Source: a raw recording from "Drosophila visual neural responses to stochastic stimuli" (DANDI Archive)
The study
The authors image neurons of the motion-detection circuit in the optic lobe of living fruit flies during visual stimulation. They alter ion channel expression in single cell types to ask how the timing of excitatory and inhibitory inputs sets the speed tuning of motion detection.

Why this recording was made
It is one of many, covering several genotypes, made to measure visual responses of individual cell types; this clip was not chosen for what it shows. The fly is a female overexpressing the potassium channel slowpoke in Mi1, an excitatory medulla input to the light-edge motion detector T4. Mi1 cells express GCaMP6f (grey, brighter when calcium rises). One fluorescence panel. The clip covers 0 to 59.69 s, the first 780 of 11576 raw frames, averaged in fours to 195 frames about 0.31 s apart (assuming 13 Hz; the series header says 3 Hz, taken to be an error), so faster changes are blurred. Stimulus content and times are not stored, and the scale is not recorded. Stored frames appear already motion-corrected; 17 strongly shifted raw frames were moved back, so black margins and jumps can occur. Stripes or uniform flicker are probably stray stimulus light. Contrast is fixed; orientation may be rotated or mirrored.

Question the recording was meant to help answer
How does Mi1 calcium vary over time during visual stimulation when slowpoke is overexpressed in these cells?

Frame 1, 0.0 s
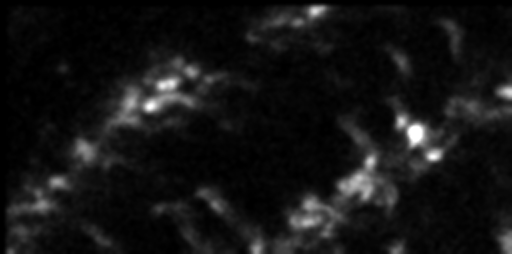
Mi1 neurons repeat about once per column of the medulla, each one carrying luminance signals from a single point in visual space. In work on normal flies, photoreceptors release histamine, which hyperpolarises L1 when light increases, so L1 releases less glutamate. Mi1 then depolarises in a largely graded way, calcium enters, and acetylcholine excites T4 dendrites in layer M10. The sign inversion needs glutamate-gated GluClα channels and is helped by GABA acting on Rdl, but it is spread over several synapses rather than resting on GluClα in Mi1 alone (PMC6845231). Here Mi1 carries extra slowpoke, a BK-type potassium channel opened by depolarisation and calcium together; it should speed repolarisation and perhaps shorten or shrink calcium signals, and the recording tests how Mi1 calcium then varies over time.

In this optical section, Mi1 arbors form lobed, beaded clusters lined up in bands, with dimmer, slender neurites running between or into them. These are probably layered arborisations (Mi1 branches in M1, M5 and M9–10) and the columnar axons linking them, cut obliquely; I cannot assign layers from one frame. The swollen beads are probably varicosities, and one next to the large arbor cluster is far brighter than its neighbours. That could mean high calcium, but also more GCaMP6f, more membrane in focus, or an unhealthy process. With no earlier frame and no stimulus record, rest and response cannot yet be told apart.

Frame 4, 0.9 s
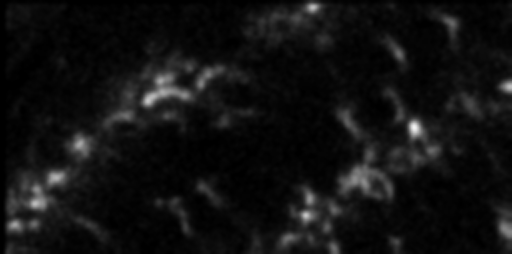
Mi1 calcium may be falling by the end of this interval, but most of the earlier change is probably tissue movement. Up to 0.6 s the outlines of the arbors change: a loop of neurite opens beside the large cluster, a curved process emerges in the opposite band, and some beads fade while others strengthen. Neurites cannot remodel that much in under a second, so the brain has most likely shifted in depth, bringing different parts of the same arbors into focus.

From 0.6 to 0.9 s the shapes hold better, yet the clusters, the connecting neurites and the very bright varicosity mostly dim together. A shared fall in calcium would fit Mi1 repolarising in many columns after a light decrement, with GCaMP6f decaying over a few hundred milliseconds. The dark gaps between arbors barely change, so stray light is not the cause, but continued drift could be, so I would not yet call it a response or credit slowpoke. The bright varicosity's fading at least shows that its brightness is not fixed in this section.

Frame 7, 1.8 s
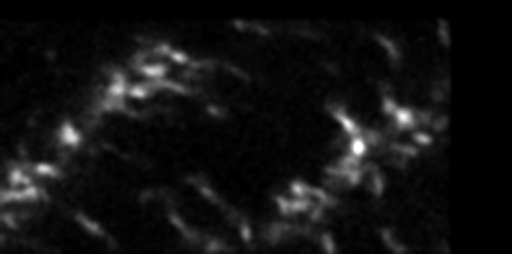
The fly's brain moves again here, probably because muscles in the head or body contract, and that accounts for most of the change in the Mi1 arbors. The arbors smear at 1.2 s, then by 1.5 s the section has jumped and different lobes and beads appear in both bands at once, too quickly for neurites to regrow. The earlier shared dimming now looks more like the start of this movement than a fall in calcium.

The shift does reveal anatomy: a slender neurite that ended short of an arbor cluster at 0.9 s is traceable into it by 1.2 s, as expected of a columnar Mi1 axon joining one of its arbors. By 1.5 s a very bright varicosity marks that junction. From 1.5 to 1.8 s the layout largely holds while this bead brightens a little more. Calcium could be rising locally there, but many arbors sharpen too, so settling focus explains it equally well, and no effect of slowpoke can be read yet.

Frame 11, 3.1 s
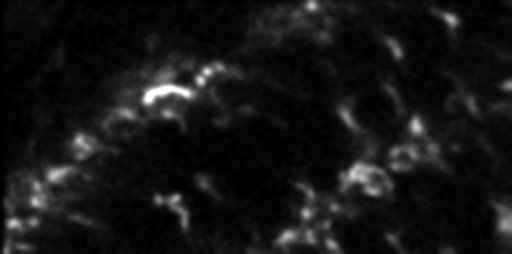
Mi1 calcium shows no clear shared change while the tissue is steady, from 1.8 to 2.5 s: both bands of arbors keep their layout and the small dimming is uneven. The brain then moves again, and by 3.1 s beads and neurites have been exchanged in both bands, too fast for growth.

The candidate for a calcium rise is one curved Mi1 process. It was already present as a bead with a faint tail; the bead leads slightly at 2.5 s, and by 3.1 s the whole process is the brightest in the section. Calcium entering along a depolarised neurite could do this, but the process also sharpens as its neighbours change, so it has more likely come into the focal plane. Likewise, the bright varicosity at the axon–arbor junction disappears into the new section, favouring focus over calcium for its earlier brightening.

Hollow, ring-like arbors now appear in the opposite band, probably Mi1 branches around unlabelled neurites of the same columns. Any slowpoke effect remains unreadable.

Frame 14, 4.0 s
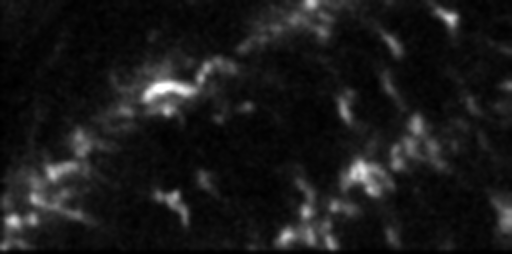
Mi1 calcium shows no clear shared rise or fall up to 3.7 s; the arbors mostly pass through a small, gradual shift in depth rather than another abrupt jump. The main layout survives from 3.1 to 4.0 s, but changes run in opposite directions within the same tissue. Beads and loops beside the curved process fade and the hollow arbors of the opposite band lose their outline, while a slender neurite farther along the first band becomes traceable into a bead and a faint stretch of arbor beyond the curved process fills in.

At 4.0 s the dark gaps between neurites brighten evenly for the first time since the clip began. That glow is probably stray light from the stimulus screen switching on, so it should mark an event the Mi1 cells can answer, and the arbors beyond the curved process are already slightly brighter above it. One partly lit frame is too short to call this a response.

The curved process stays brightest and widens slightly. After a brief calcium rise, GCaMP6f should have dimmed noticeably over 0.9 s, so this favours sustained calcium, high indicator content or membrane lying in focus. Its core is near display saturation, however, so modest calcium changes could be hidden, and slowpoke's effect remains unreadable.

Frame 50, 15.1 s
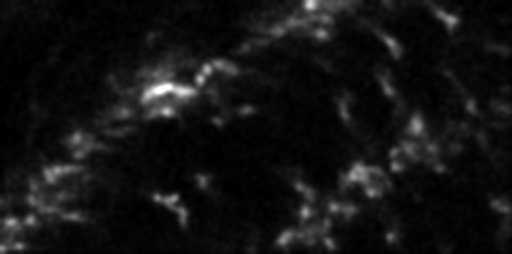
Mi1 calcium now rises and falls with repeated light. The dark gaps between arbors brighten evenly for about 2 s at a time, starting near 4.1, 8.2 and 12.2 s, as stray light from a screen flashing 2 s on and 2 s off would do. Above that glow, the hollow arbor of the opposite band brightens about 1.7-fold and the varicosity beside it two- to two-and-a-half-fold within about 0.3 s of the second and third onsets. First-band arbors rise too, and all settle again, some while the light is still on. The first response is weaker and mixed with refocusing.

This is the ON response expected of Mi1: L1 hyperpolarises, Mi1 is released from inhibition, depolarises and admits calcium. In other flies, Mi1 calcium jumps at light onset and decays to a plateau within 2 s (PMC6845231).

The branched neurite between the bands does the reverse, dimming during light and rebrightening in the dark. Surround inhibition could lower its calcium; a depth shift tied to the flashes is another possibility, since the brain does move slightly with them.

The curved process follows no flash clearly, so its brightness is mostly high GCaMP6f or membrane in focus. Arbors return to nearly the same section after each shift, which argues against remodelling. The flies' extra slowpoke does not abolish the ON response.

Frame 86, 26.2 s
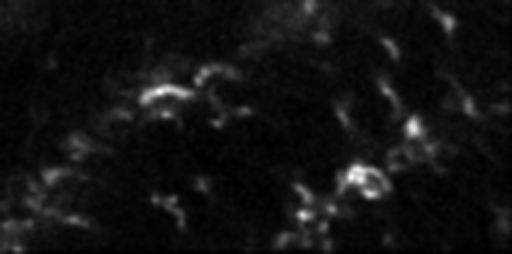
Mi1 calcium answers three more flashes, at about 16.3, 20.2 and 24.2 s, each again marked by a 2 s glow in the dark gaps. With each onset, arbors in both bands and the varicosity brighten, so the two bands share one stimulus, as neighbouring columns should when a whole screen lights up.

The columns differ in how long they hold calcium. During the sixth flash, arbors at the far end of the first band brighten between 24.0 and 24.6 s, stay bright through 25.5 s and fall by 26.2 s, just as the light goes off. Arbors beyond the curved process instead peak at onset and lose most of the rise within about a second. The hollow arbor of the opposite band stays bright until 26.2 s. Different layers, receptive-field positions or slowpoke levels could make some arbors transient and others sustained.

The branched neurite dims at all three onsets and recovers in the dark, which fits suppression by light, though focus still competes: a first-band cluster collapses to a compact bead at 24.6 s and then regains its lobes. An abrupt movement at 21.8 s cuts into the end of one flash. Without a control fly, the decays cannot be attributed to slowpoke.

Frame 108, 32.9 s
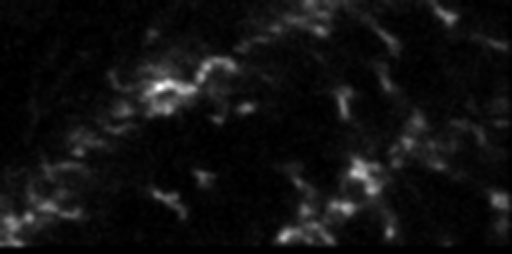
Mi1 calcium rises with a seventh flash, from about 28.2 to 30.1 s, and then declines when the flashes stop. Far-end arbors of the first band more than double, from dim at 28.0 s to bright at 28.6 to 29.8 s, and hold most of that rise until the light goes off. The varicosity also doubles at onset but is back near baseline by 29.2 s, so sustained and transient ON responses sit in neighbouring tissue. The raised diffuse signal until 29.8 s is the stray stimulus light itself; the arbor changes remain after it is subtracted.

Far-end arbors then fade slowly, still raised at 31.4 s and dim by 33 s, while adjoining first-band arbors keep their outlines. GCaMP6f decay is faster than this, so calcium may be declining gradually, unless focus drifts.

The branched neurite again dims with the light and has largely recovered by 30.5 s, with partial recovery before the light ends. It therefore behaves as a light-suppressed process, though what suppresses it is a guess.

In the opposite band, the hollow, ring-like arbor has become a lobed cluster and a thin process appears beside it, mainly a new depth. Regular flashes help separate response from movement, but slowpoke's effect on decay still needs a control.

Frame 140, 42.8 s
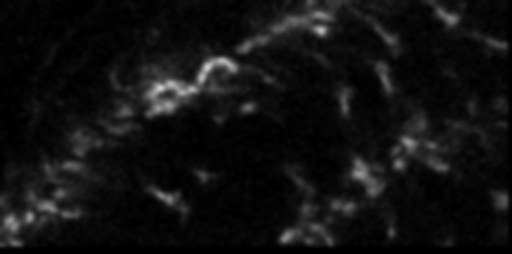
Mi1 calcium now rises as a wave travelling through the columns, a different pattern from the simultaneous responses to the flashes. No flash glow appears after 30 s and most arbors are dim by 35 to 36 s. The far-end arbors of the first band then brighten from about 39.1 s and the opposite-band arbors farther along peak at 39.7 s. The lobed cluster follows at 40.0 s, the neighbouring ring-shaped cluster at 40.3 s and the beaded neurite beside the curved process, which triples, at 40.3 to 40.6 s. Arbors beyond the curved process come last, at 40.9 to 41.2 s, and by 41.8 s nearly all are dim again. Outlines largely hold and the gaps between neurites stay nearly dark, so stray light or a depth shift explains this poorly.

Neighbouring Mi1 cells view neighbouring points in space, so a bright edge or bar crossing the visual field in about 2 s would probably depolarise them in this order. Linking neurites brighten with arbors in both bands, as expected if calcium rises throughout each columnar cell.

Most patches lose half their signal within 0.2 to 0.6 s, roughly as GCaMP6f and the frame interval allow, while the far-end arbors fade more slowly. Extra slowpoke does not abolish the response; whether it shortens it needs a control. The curved process brightens modestly and recovers, so its steady glow is mostly baseline.

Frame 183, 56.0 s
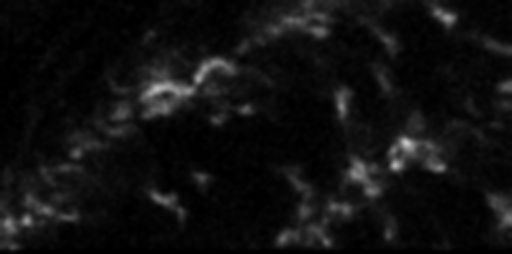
Mi1 calcium sweeps through the columns a second time, now in the opposite order. The first-band arbors beyond the curved process lead at 52.9 to 53.5 s. The beaded neurite follows at 53.8 to 54.2 s, the curved process and the opposite band's ring-shaped cluster at 54.2 s, and the lobed cluster at 54.5 s. The opposite-band arbors farther along and the far-end arbors of the first band, which led the first sweep, peak last at 54.8 s. An edge or bar crossing the visual field in the reverse direction would do this. Reversal argues against a wave that always spreads from one end, and suits Mi1, which reports local light while direction selectivity first arises in T4 (PMC6917495).

Before the sweep, the brain moves at 43.4 s and settles into a different section from about 45.5 s. Far-end arbors are brighter from 44 to 47.4 s and fade by 49 s; calcium or depth could explain that. The section shifts partly back from about 52 s, but it cannot produce so ordered a sequence of brief peaks.

Slender neurites light up in step with nearby arbors, as expected if calcium enters throughout columnar cells. The ring-shaped and lobed clusters lose half their signal in about 0.2 and 0.35 s, too close to the frame interval to separate; the lobed cluster's weak tail may be partly movement. Slowpoke's effect on duration needs a control.

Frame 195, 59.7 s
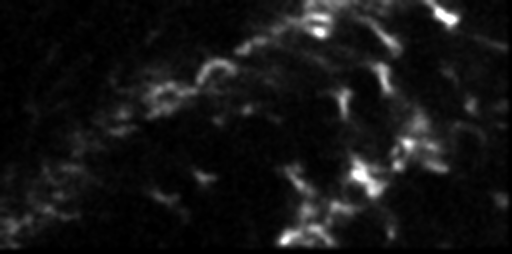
Mi1 calcium begins a third sweep at the end of the clip, after about 3 s near rest, and its order matches the second sweep. From 56.0 to 59.1 s the arbors largely hold their layout while the lobed cluster and the first-band cluster around the curved process dim slightly, as if calcium were still settling. At 59.4 s the first-band arbors beyond the curved process rise about two-and-a-half-fold and the beaded neurite doubles. By 59.7 s the beaded neurite is already falling, while the lobed cluster and the opposite-band arbors farther along have risen about two-and-a-half-fold in a single frame. The slender neurites between the bands brighten too, which fits calcium entering throughout whole columnar cells.

The curved process brightens only briefly and modestly, and the far-end arbors of the first band stay dim. Outlines largely hold, so stray light or refocusing is unlikely to explain such selective, ordered brightening. A bright edge or bar entering from the same side as before probably does. The rise reaches the opposite band sooner than in the second sweep, which may mean a faster stimulus.

The clip ends before most arbors decay. Mi1 cells with extra slowpoke still produce steep calcium rises from a low baseline, but whether the channel shortens or shrinks them needs control flies and stimulus timing.

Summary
Mi1 neurons repeat across medulla columns. In normal flies, a light increment depolarises Mi1, calcium enters, and acetylcholine excites T4. Here extra slowpoke, a BK-type potassium channel, should speed repolarisation. Until about 4 s, brain movement swaps arbors in and out of focus. From 4.1 to 30.1 s, seven flashes, about 2 s on and 2 s off, show as an even glow of stray light in the gaps. Above that glow, most arbors, the opposite-band varicosity and several linking neurites brighten at onset and settle again, while one branched neurite does the reverse. The section shifts but returns, showing reversible displacement rather than neurite remodelling.

After the flashes stop, calcium passes through the columns in sequence at 39.1–41.2 s and again, in the opposite order, at 52.9–54.8 s. A third sweep begins at 59.4 s in the same order as the second. Edges or bars crossing the visual field in opposite directions would activate neighbouring Mi1 cells this way. The brain moves at 21.8 and 43.4 s, and the section changes near 45.5 s.

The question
The movie answers the question partly. With slowpoke overexpressed, Mi1 calcium still rises at each light onset, most clearly from the second flash on, by roughly 1.5- to 2.5-fold in responsive arbors. Some arbors relax within about a second and others hold until the light goes off. In the sweeps, calcium rises column by column and falls again, with half-decays of about 0.2–0.6 s in most arbors and about 0.7–1.1 s at the far end of the first band. GCaMP6f kinetics and frame averaging limit this timing, and the third sweep is cut off. The stray-light glow ties the flash responses to the stimulus; the sweeps are probably visual, but nothing in the clip marks their stimulus. Without a matched control fly, the movie cannot show that slowpoke shortens or shrinks these signals.

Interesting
Neighbouring arbors answer the same flash with different time courses. About 1.2 s into the light, far-end arbors of the first band keep about four fifths of their rise, but arbors beyond the curved process keep less than a fifth. Medulla layer, receptive-field position or uneven slowpoke could cause this. Confidence is moderate that they differ and low on cause. Single-cell labelling with slowpoke staining would test it.

The branched neurite between the bands dims in every flash and rebrightens in the dark. Surround inhibition, an unintended labelled cell, or a depth shift tied to the flashes could explain it. Confidence is high in the pattern and low on cause. A calcium-insensitive red marker in Mi1, with flashes of small and large spots, would separate these.

The order of activation reverses between sweeps, and slender neurites brighten with nearby arbors. Mi1 columns therefore seem to report where light is, leaving direction to T4, with calcium probably entering along the whole columnar cell, including the axon. Confidence is moderate, since stimulus direction is not stored and cell identity is not traced. Moving bars at known times, with volumetric imaging of sparsely labelled Mi1 cells, would test it.

